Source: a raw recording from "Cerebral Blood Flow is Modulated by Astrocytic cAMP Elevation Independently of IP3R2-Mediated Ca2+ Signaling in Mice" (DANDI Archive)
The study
Astrocytes wrap the brain's blood vessels. The authors ask whether raising astrocyte cAMP changes vessel diameter, and whether that needs calcium release through the IP3 receptor type 2 (IP3R2). Cortical astrocytes express bPAC, a bacterial enzyme that makes cAMP under blue light, delivered by AAV.

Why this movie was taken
It is one of many recordings comparing IP3R2 knockout and wild-type mice; it was not chosen for what it shows. An awake female IP3R2 knockout, 15 weeks, is filmed from above over somatosensory cortex. Albumin-mScarlet labels blood plasma, so surface vessels are bright; neither cAMP nor calcium is shown. Left: fluorescence. Right: smoothed change from the first 14 s, black -5% to white +5%, mid-grey none. Bright lines along both walls mean widening, dark lines narrowing, one of each movement. Blue light is on from 14.2 to 15.2 s; its leak may dim all vessels then. The clip is an excerpt, 0 to 89.4 s, 150 frames, about 0.6 s apart, each averaging three raw frames. Small sideways shifts were corrected and broad brightness changes divided out; slow, even brightening of vessels can come from background bleaching. Scale not recorded.

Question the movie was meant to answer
Does vessel diameter change after the blue-light pulse in a mouse lacking IP3R2, and if so where, when and in which direction?

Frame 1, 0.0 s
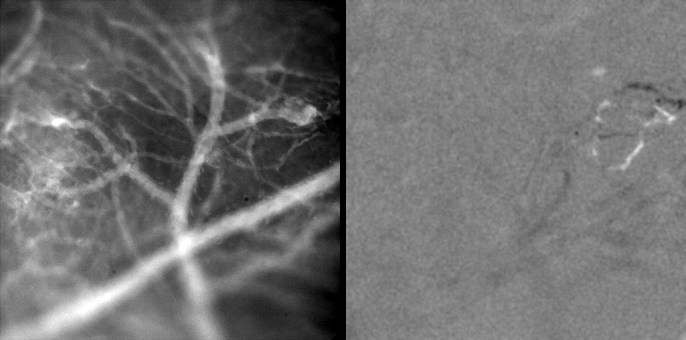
Blood is flowing through the surface vessels of an awake mouse's somatosensory cortex, where vessel width is normally set by mural cells, mainly arteriolar smooth muscle, whose tone can be adjusted by the astrocyte endfeet wrapping arterioles as they enter the tissue. Albumin-mScarlet in the plasma outlines a wide trunk, a branching vessel that meets or crosses it, and a mesh of finer vessels. The wide trunk is probably a vein and the branching tree may be arterial, but neither flow direction nor pulsation is shown to settle this.

The blue pulse should make bPAC raise cAMP in astrocytes. In other work IP3R2 is the main route for calcium release from astrocyte stores, although small calcium events persist without it (PMC12293227), so a diameter change in this knockout would mean that cAMP can reach mural cells without it.

For now the bed is near its resting calibre: the large vessels show no paired lines along their walls. The short vessel beside the branching stem is slightly dim across its width, probably a spontaneous fluctuation. The strong signals lie in a few fine vessels next to the side branch, where whole short segments are brighter or darker than their average. Their plasma content probably differs at this moment as red cells pass, stall or clear, rather than their walls having moved.

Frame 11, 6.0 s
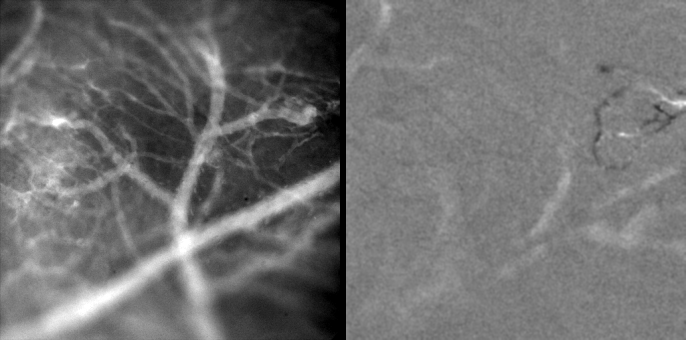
The bed is fluctuating around its resting calibre, and since the blue light is still 8 s away, none of this is driven by bPAC. The wide trunk is about 2% wider at 2.4 s, then darkens along both walls around 4 to 5 s, a narrowing of about 3%. By 6.0 s those lines are gone, and patchy brightening lies along parts of its edges. The short vessel beside the branching stem, vessels next to the wide trunk and one in the far corner dim and brighten in the same rhythm, mostly across their whole width. Such shared, quickly reversing swings suggest passive changes in blood volume or plasma content with breathing or movement, or slight focus shifts, more than local mural-cell tone.

In the fine loop, segments keep switching between bright and dark within about a second, supporting irregular red-cell passage. A light response will have to outlast these swings.

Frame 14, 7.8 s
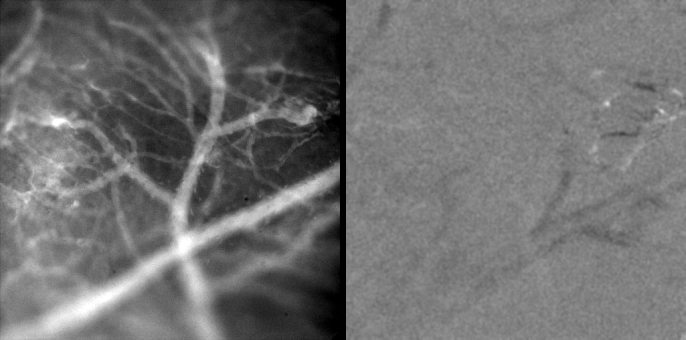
Before any blue light, the bed swings back the other way: vessels that held slightly more plasma signal at 6.0 s lose the excess by 7.2 s and are slightly below average at 7.8 s. The short vessel beside the branching stem, the vessels next to the wide trunk and the one in the far corner reverse together, while faint dark lines return along the trunk's edges, a trace of narrowing at most. With the dip at 4 to 5 s, this makes a cycle of about 3 s, faster than the roughly 10 s typical of arteriolar vasomotion in other work. Passive pressure or movement effects therefore remain likelier than smooth-muscle tone; breathing, sampled too slowly here, could also appear as such a slow beat.

In the fine loop, the dark arm breaks up, a neighbouring branch brightens along its length by 7.2 s and then fades, and a short cross-link flips from bright to dark. This patchwork fits plasma gaps and red-cell trains passing through, not wall movement.

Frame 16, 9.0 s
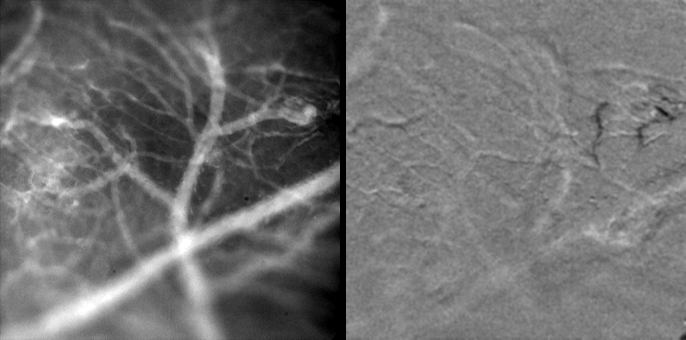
The brain has probably shifted slightly under the window, as it can when an awake mouse moves or tenses. At 8.4 s most vessels sit near their average, but by 9.0 s many fine vessels across the field carry a bright line on one side and a dark line on the other. That is displacement, not dilation, and light is still 5 s away.

At the same time the vessels that swing together brighten again: the short vessel beside the branching stem, those next to the wide trunk and the one in the far corner. Their last peak was at 6.0 s, so this fits the roughly 3 s beat, but movement or refocusing could contribute. The wide trunk shows no clear paired widening.

In the fine loop, one segment goes from bright at 8.4 s to dark along its length at 9.0 s, as do other short links nearby. Red cells probably displaced plasma there, a change too local for movement alone.

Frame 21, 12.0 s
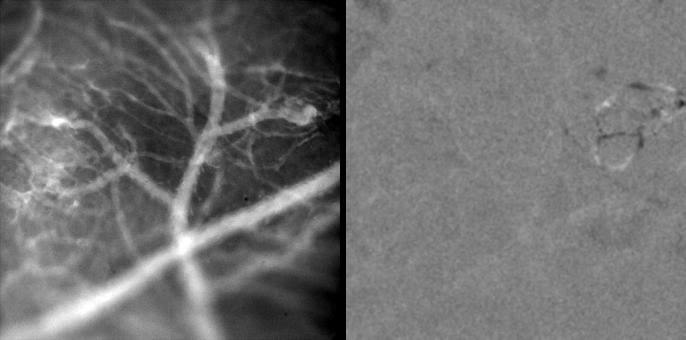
The bed settles back to baseline, with light still 2 s away. The wide trunk first swells by about 4%, its largest widening so far: at 9.6 s bright lines run along parts of both its walls, stronger along the lower one. The short vessel beside the branching stem brightens with it. By 10.8 s the paired lines have blurred into a faint band, nearly gone at 12.0 s. The one-sided lines on fine vessels vanish too, so the brain has probably slid back into place. A brief pressure or blood-volume surge with movement fits this better than a change in smooth-muscle tone, though refocusing could contribute. No new peak appears at 12.0 s, which weakens my steady 3 s beat.

In the fine loop, both arms stay dark until 10.8 s, then break into short dark remnants. By 12.0 s the lower arc is bright and the cross-link, formerly bright, is dark. Red cells have probably been rerouted there, leaving plasma in the arc, as happens at capillary branch points in other work.

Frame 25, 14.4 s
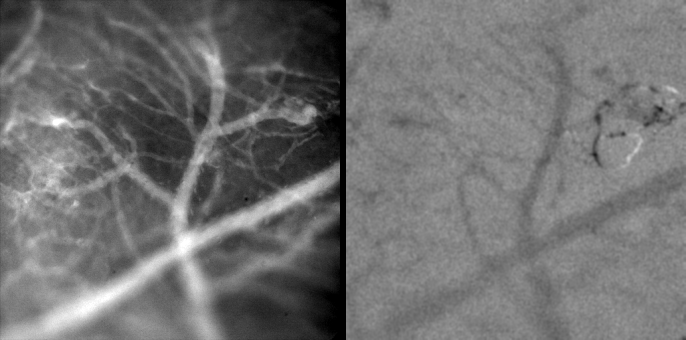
The blue light has just come on, so astrocytic bPAC should be starting to make cAMP, but no vessel wall has visibly responded. At 14.4 s the wide trunk, the branching stem and its side branches all dim across their whole width, without distinct paired wall lines. Such simultaneous dimming is what the light leak should produce; it is not evidence of constriction and could hide a small change.

Another spontaneous dip came just before the light. At 12.6 s the short vessel beside the stem, those next to the trunk and one in the far corner darken, with faint dark edges on the trunk; by 13.8 s this has partly reversed. A passive volume or movement effect remains likeliest, now at irregular intervals.

In the fine loop, one arm fills with plasma signal at 12.6 to 13.2 s, then turns dark by 13.8 s as the opposite arm brightens. Red cells have probably switched paths, and since this began before the light, bPAC did not cause it.

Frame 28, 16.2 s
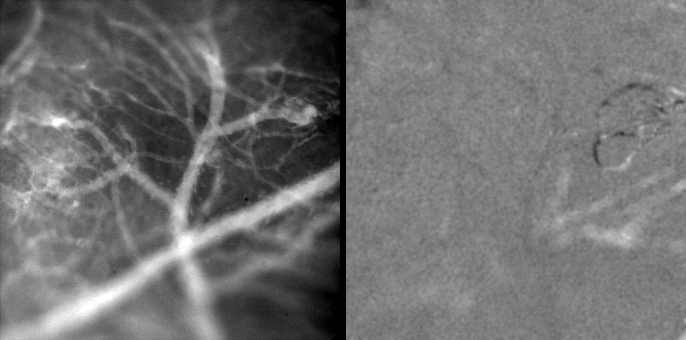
About a second after the blue light ends, the wide trunk swells by about 2% along its upper stretch: at 16.2 s faint bright lines run along both walls, while the short vessel beside the stem and those next to the trunk brighten across their width. This is not yet a convincing cAMP response, because the same vessels did as much at 9.6 s, before any light. The branching stem shows no paired lines. If astrocytic cAMP were relaxing arteriolar smooth muscle, I would expect arterioles to widen first and veins to fill later, so a passive volume surge or movement remains likelier unless the widening persists. The mouse could also be reacting to the flash: in another recording of it, a trunk swells by about 12% at 15.6 s, though nothing here shows behaviour.

The trunk and stem largely lose their dimming by 15.6 s, supporting light leak, although the short vessel's darkening at 15.0 s may include another spontaneous dip.

In the fine loop, one arm stays dark and the opposite one bright throughout, and plasma signal extends into the lower arc by 16.2 s. Red-cell routing probably persists across the pulse, with no clear effect of light.

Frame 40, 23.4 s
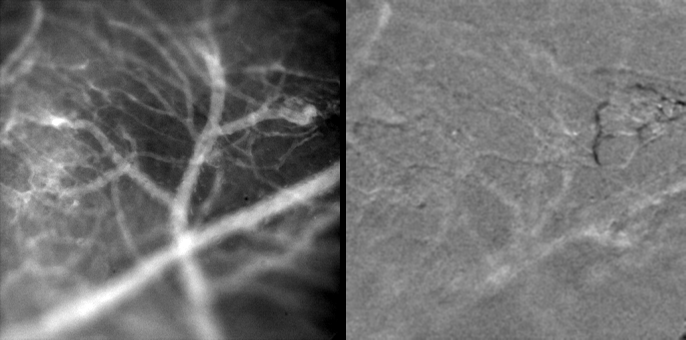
Eight seconds after the light pulse, the bed has not settled into a sustained dilation or constriction. The trunk's paired bright lines were gone by 17.4 s, which supports a passive surge at 16.2 s over a cAMP response. By 21.0 s the short vessel beside the stem and part of the trunk's edge had darkened slightly.

At 23.4 s the short vessel and those next to the trunk brighten again, but the trunk's bright line follows mainly its lower wall, while fine vessels across the field show dark or bright edges. The brain has probably shifted or refocused. The stem's left branch also brightens faintly, without clear paired lines; arteriolar relaxation would have to persist and widen both walls. The far-corner vessel brightens at 18.6 to 19.8 s, fades, then partly returns.

In the fine loop, the dark arm persists. Its upper continuation flips from bright at 21.0 s to dark by 22.2 s as the opposite arm loses its excess plasma signal, so red cells have probably been redistributed again.

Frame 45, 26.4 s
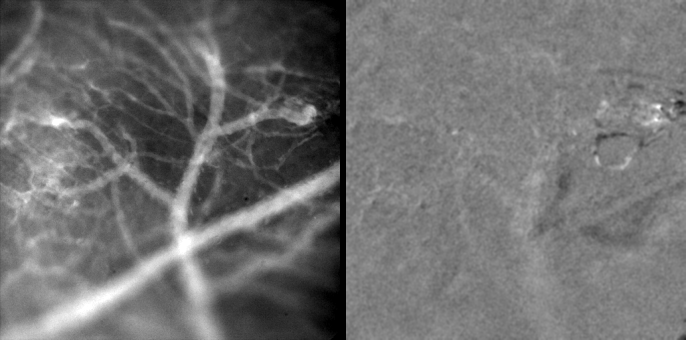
The veins swell and drain again, and the branching stem moves the opposite way. At 24.0 s the wide trunk is about 3.5% wider, with bright lines along both walls, while the brain is still slightly displaced, so real filling and movement go together. The swelling fades by 25.8 s, as does the far-corner vessel. By 26.4 s the trunk is about 2% narrower than baseline and the short vessel beside the stem and those next to the trunk are dark, another brief fill-and-drain swing.

Meanwhile the stem brightens faintly in a broad band from 25.8 s, and at 26.4 s its continuation beyond the trunk does too, suggesting that one vessel, probably an artery, crosses the trunk. This opposition does not need light: at 12.6 s, as the veins dimmed, the left branch and continuation also gained faintly. Early arteriolar relaxation is possible 11 s after the light, but without clear paired wall lines, refocusing, slow brightening or the division of broad brightness could explain it; persistence will be the test.

In the fine loop, the cross-link fills with plasma from 24.0 to 25.8 s, then darkens as the lower arc brightens, another probable red-cell rerouting.

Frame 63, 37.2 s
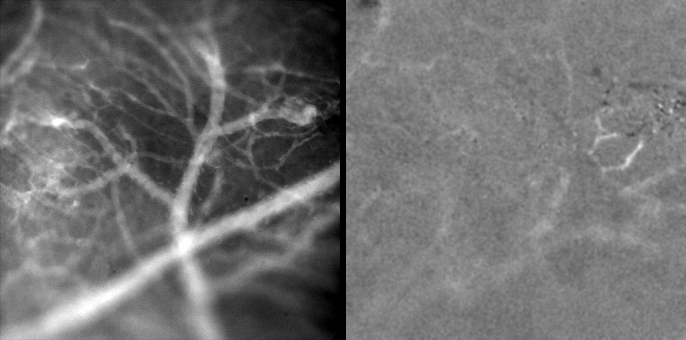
The wide trunk stays slightly narrowed for several seconds while the branching stem settles at a faint gain. From 26.4 to 30.0 s the trunk averages about 2% narrower, with dark lines along both walls of its upper stretch at 28.2 s; this is no deeper than the dip at 4.8 s, before the light, but lasts longer. It eases by 31.2 s and partly returns from 34.2 to 36.6 s. The stem, its left branch and its continuation beyond the trunk hold roughly half a percent of extra signal, highest at 34.2 s and dipping at 37.2 s as the veins refill. The stem's width stays within about 1% of baseline. A weak arteriolar relaxation, even one squeezing veins in the closed skull, is possible, but a gain without clear paired wall lines suits slow background bleaching or a focus change as well, with the fast dips mirroring venous filling. A cAMP response is not established.

By 37.2 s the short vessel and those next to the trunk refill, while the trunk brightens mainly along its upper wall, without a brain shift like the one at 24.0 s.

In the fine loop, plasma signal stays high in one arm, weakening at 33.6 to 35.4 s; the opposite arm darkens, then brightens by 37.2 s, consistent with continued red-cell rerouting.

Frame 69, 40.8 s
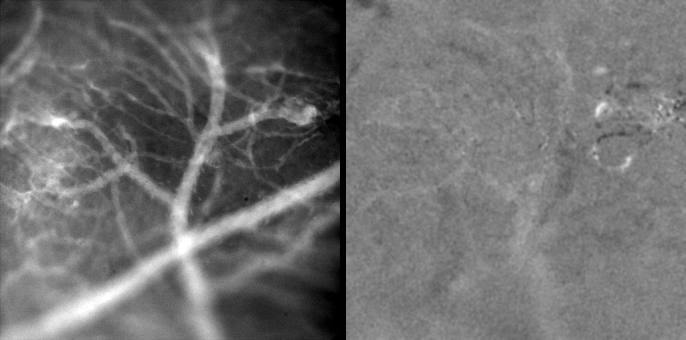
The probable veins fill and drain once more, and the branching stem dips and recovers against them. At 37.8 s the wide trunk is about 3.6% wider, with bright lines along both walls, while the short vessel beside the stem, those next to the trunk and the far-corner vessel brighten. The brain is hardly displaced this time, so movement need not accompany every surge. Most of the filling is gone by 38.4 s, and the short vessel is darker than baseline at 40.8 s.

The stem and its continuation give up part of their gain as the veins fill, regain it at 38.4 s, when the stem reaches about 0.8%, and stay faintly bright to 40.8 s, still without clear paired wall lines and with the stem's width within about 1% of baseline. Dips and recoveries within about a second suit focus or pressure changes better than cAMP acting on smooth muscle, although a weak arterial widening beneath them remains possible.

In the fine loop, one arm turns dark by 37.8 s; the cross-link then darkens from 39.0 s while the lower arc regains plasma signal, probably more red-cell rerouting.

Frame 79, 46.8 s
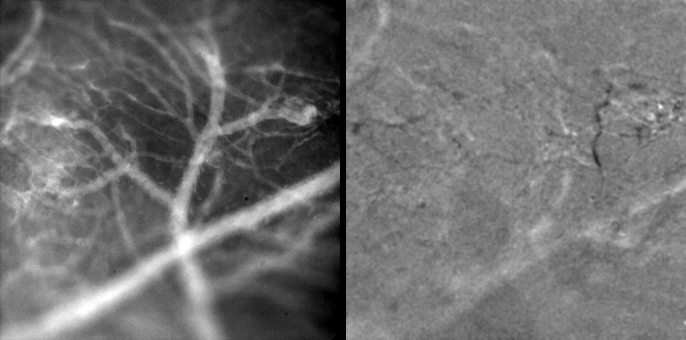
The branching stem brightens again and then loses part of its gain as the probable veins refill, the same opposition seen before. From 43.8 to 45.6 s the stem, the base of its left branch and its continuation beyond the trunk carry a broad gain, still without distinct paired wall lines. By 46.8 s the stem has lost about half of it and the continuation nearly all. Arteriolar smooth muscle usually changes tone over seconds, so a drop within about 1.2 s suits a focus or pressure shift better than fading cAMP-driven relaxation, 31 s after the light.

At 46.8 s the short vessel beside the stem, one next to the trunk and the far-corner vessel brighten together. The trunk's bright line follows mainly its lower wall on both sides of the crossing, while fine vessels show dark edges, so displacement probably accompanies the filling.

In the fine loop, the lower arc keeps its plasma signal until 45.6 s, then loses it as the opposite arm darkens along its length, probably another red-cell redistribution.

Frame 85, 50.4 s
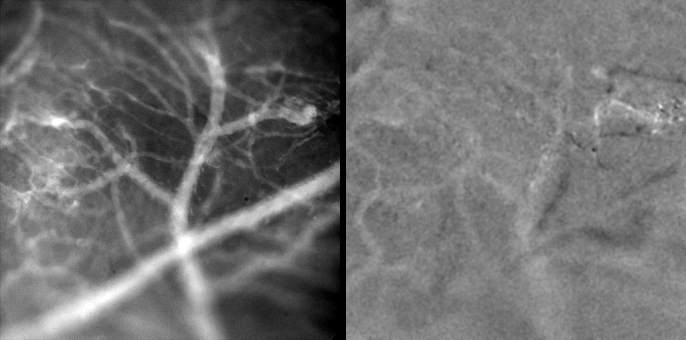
The wide trunk, probably a vein, distends and drains in its clearest widening so far, about 6%. Bright lines run along both walls at 47.4 to 48.0 s while the brain stays slightly displaced, as it was at 46.8 s. The short vessel beside the stem, those next to the trunk and the far-corner vessel fill with it. The trunk's lines fade from 48.6 s; by 50.4 s the neighbouring vessels are below baseline and the trunk has a faint dark upper edge. A passive venous surge, perhaps from movement or straining, fits better than a cAMP response starting 32 s after the light: in cultured neurons, a bPAC-driven cAMP signal peaked about a second after a brief flash and halved in 10 s (PMC8522238), though astrocytes may differ.

The branching stem gains slightly at 48.6 s, while the trunk is still widened, so the opposition between them is not strict. Its gain at 50.4 s, shared by its left branch and continuation, still lacks paired wall lines.

In the fine loop, the dark arm shortens from 48.6 s and its upper part is bright by 50.4 s, while the cross-link stays dark: probably plasma returning as red cells reroute.

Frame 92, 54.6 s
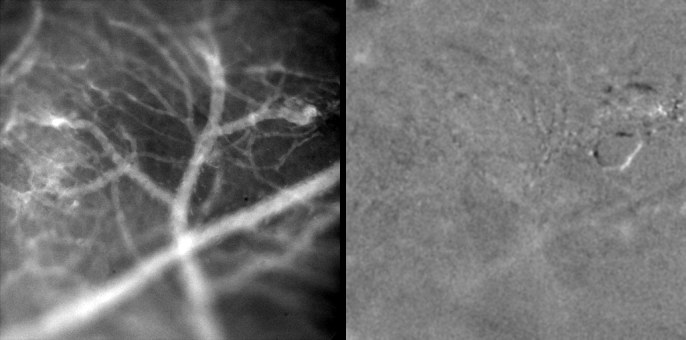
The bed undershoots after the venous surge, and about 39 s after the light it is returning toward its resting calibre, with no dilation left. The vessels next to the wide trunk stay below baseline until 52.8 s and recover by 53.4 s. The trunk itself is 2 to 3% narrower from 51.6 to 54.0 s, when dark lines run along both walls of its upper stretch and the short vessel beside the stem darkens again; at 54.6 s it is still slightly narrow. A collapse that follows the surge in the same vessels suits passive pressure or volume changes in probable veins. The branching stem has lost about half of its gain by 51.6 s and its width has hardly changed, which weakens the case for slow, cAMP-driven arteriolar relaxation.

In the fine loop, plasma signal appears in the upper part of the outer arm at 53.4 s and extends into the lower arc by 54.0 s, while the opposite arm darkens. A plasma-rich stretch has probably entered one path as red cells fill the other, though flow direction is uncertain at this frame rate.

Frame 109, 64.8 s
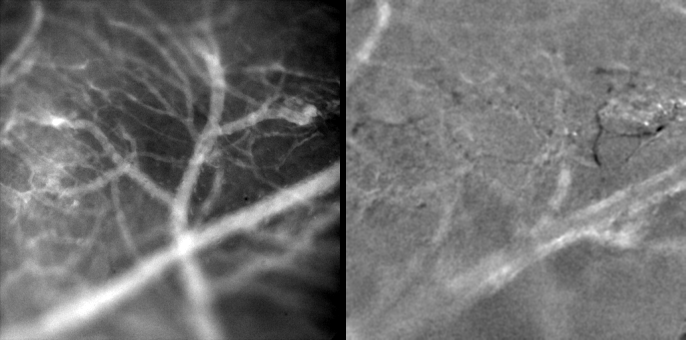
The wide trunk, probably a vein, distends again after about nine seconds slightly below its resting calibre, when it was 2 to 3% narrow at 59.4 to 60.0 s and at 61.8 to 62.4 s. The brain moves first: by 63.6 s fine vessels carry thin edges from a slight displacement while the trunk is still a little narrow. About a second later, between 64.2 and 64.8 s, bright lines appear along both walls, strongest along the lower wall, a widening of nearly 6%, and the short vessel beside the stem, those next to the trunk and the far-corner vessel fill with it. Displacement also began with or just before the fillings at 9.6 and 47.4 s, so movement or straining that raises venous pressure is likelier than a cAMP response 50 s after the light. The branching stem's faint gain at 58.2 to 60.0 s weakens, and it shows no clear paired widening as the trunk fills.

In the fine loop, the inner arm is dark until 58.2 s, then fills with plasma by 60.0 s except for a small dark spot at its lower end that stays through 63.0 s, probably red cells paused there. By 64.8 s the arm and cross-link are dark again as red cells return.

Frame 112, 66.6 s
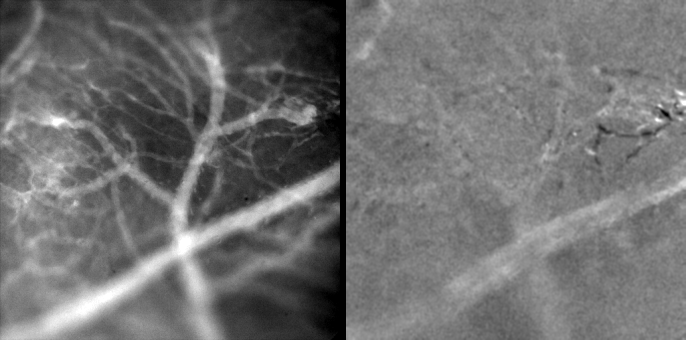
The wide trunk, probably a vein, reaches its fullest point of the movie so far and then drains, so this surge is about as brief as the one at 47.4 s. At 65.4 s it is about 9% wider, and continuous bright lines follow both its walls. They weaken at 66.0 s and by 66.6 s have blurred into a faint band. The short vessel beside the stem and those next to the trunk lose most of their excess sooner, by 66.0 s, perhaps because small tributaries empty before the trunk. A passive pressure or volume change fits this collapse within about 1.2 s better than cAMP acting on mural cells some 50 s after the light. The stem's continuation keeps a faint gain without paired wall lines, so arteriolar relaxation remains unproven.

In the fine loop, the inner arm's dark line breaks up and a bright spot appears beside it, while the cross-link stays dark and the outer arm darkens. Red cells have probably shifted toward that path.

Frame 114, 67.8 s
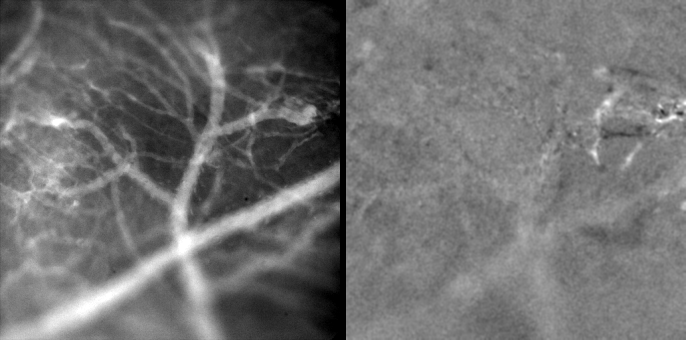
The wide trunk, probably a vein, finishes draining, and its neighbours undershoot. The trunk's broad excess fades through 67.2 s to a faint trace at 67.8 s, back at resting width, when the vessels beside it fall below baseline and the far-corner vessel has lost most of its gain. The surge at 47.4 s ended with the same undershoot, which again suits a passive volume or pressure swing. The lower stem brightens faintly at 67.2 s and keeps that gain at 67.8 s, when the continuation beyond the crossing brightens too, again as the veins empty. Without paired wall lines, this does not establish arteriolar relaxation some 53 s after the light.

In the fine loop, the inner and outer arms are still dark in part at 67.2 s, then both turn bright by 67.8 s while the cross-link between them stays dark. Plasma-rich stretches have probably replaced red cells in both arms, with red cells remaining in the link. So fast and selective a switch fits changing blood content, not wall movement.

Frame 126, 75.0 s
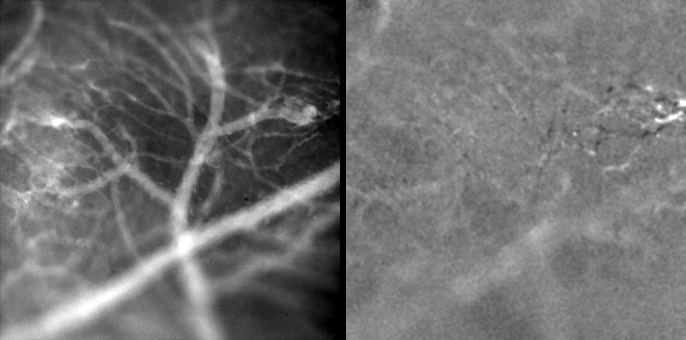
The bed rests after the surge, then the branching stem gains and the probable veins begin to refill. The wide trunk stays near resting calibre, with only a blurred, faint gain. From 71.4 to 73.8 s the stem's lower part, its left branch and the continuation beyond the trunk brighten together, and most of this gain is gone at 75.0 s, when the short vessel beside the stem and those next to the trunk fill and the far-corner vessel is bright again. The same alternation occurred around 46 s. A weak arterial widening before venous filling is possible, but without paired wall lines, a focus or pressure shift explains it as well. Some 60 s after the light, no lasting diameter change is established.

In the fine loop, the cross-link stays largely dark. The outer arm darkens by 70.2 to 71.4 s while the lower arc fills with plasma signal; by 73.8 s arc and outer arm are both bright, and the arc remains so at 75.0 s. Red cells and plasma-rich stretches probably keep alternating there.

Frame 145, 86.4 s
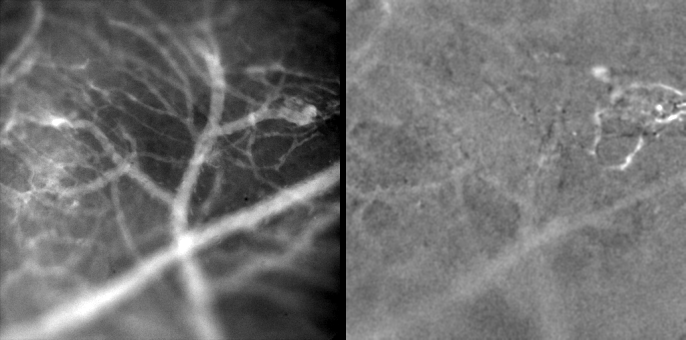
The large vessels stay close to resting calibre, with no clear wall movement up to 71 s after the light. The refilling that began at 75.0 s passes, and the vessels next to the wide trunk fill again only briefly, around 82.8 s. The stem, its left branch and its continuation mostly carry a faint gain across their whole width throughout, and the trunk joins them as its own broad gain slowly grows. With no paired wall lines, and with probable artery and vein brightening together, background bleaching or a focus drift explains this better than cAMP-driven relaxation.

In the fine network, an arching vessel above the loop fills with plasma signal between 78.6 and 80.4 s and holds it to 84.6 s, then weakens. The loop's arm nearest the stem, dark at 76.8 to 78.6 s, turns bright by 86.4 s, while the cross-link stays mostly dark and the lower arc bright. Red cells have probably been routed away from some paths for several seconds. Such long holds are not tied to the light: the arm nearest the stem had already stayed dark for about 12 s from 13.8 s, a switch that began before the pulse.

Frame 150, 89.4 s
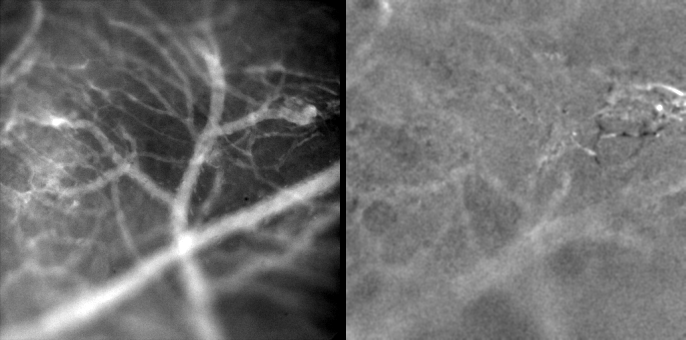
The probable veins begin to refill as the recording ends, about 74 s after the light. From 88.2 s the short vessel beside the stem brightens across its width, and by 88.8 to 89.4 s the vessels next to the wide trunk and the far-corner vessel join it. The trunk's gain stays broad, without clear paired wall lines, so this is at most the start of another passive filling swing. The branching stem shows no distinct widening either. No sustained, light-locked diameter change was established in this knockout, but a weak one could hide beneath these swings, and with cAMP unseen, bPAC's effect on the astrocytes is untested here.

In the fine loop, the arm nearest the stem loses its plasma excess by 87.0 s and is dark by 88.2 s; the lower arc fades from 88.8 s and is lost by 89.4 s. The cross-link's near end turns bright while the rest stays dark. Red cells have probably refilled the arm and arc as plasma entered part of the link.

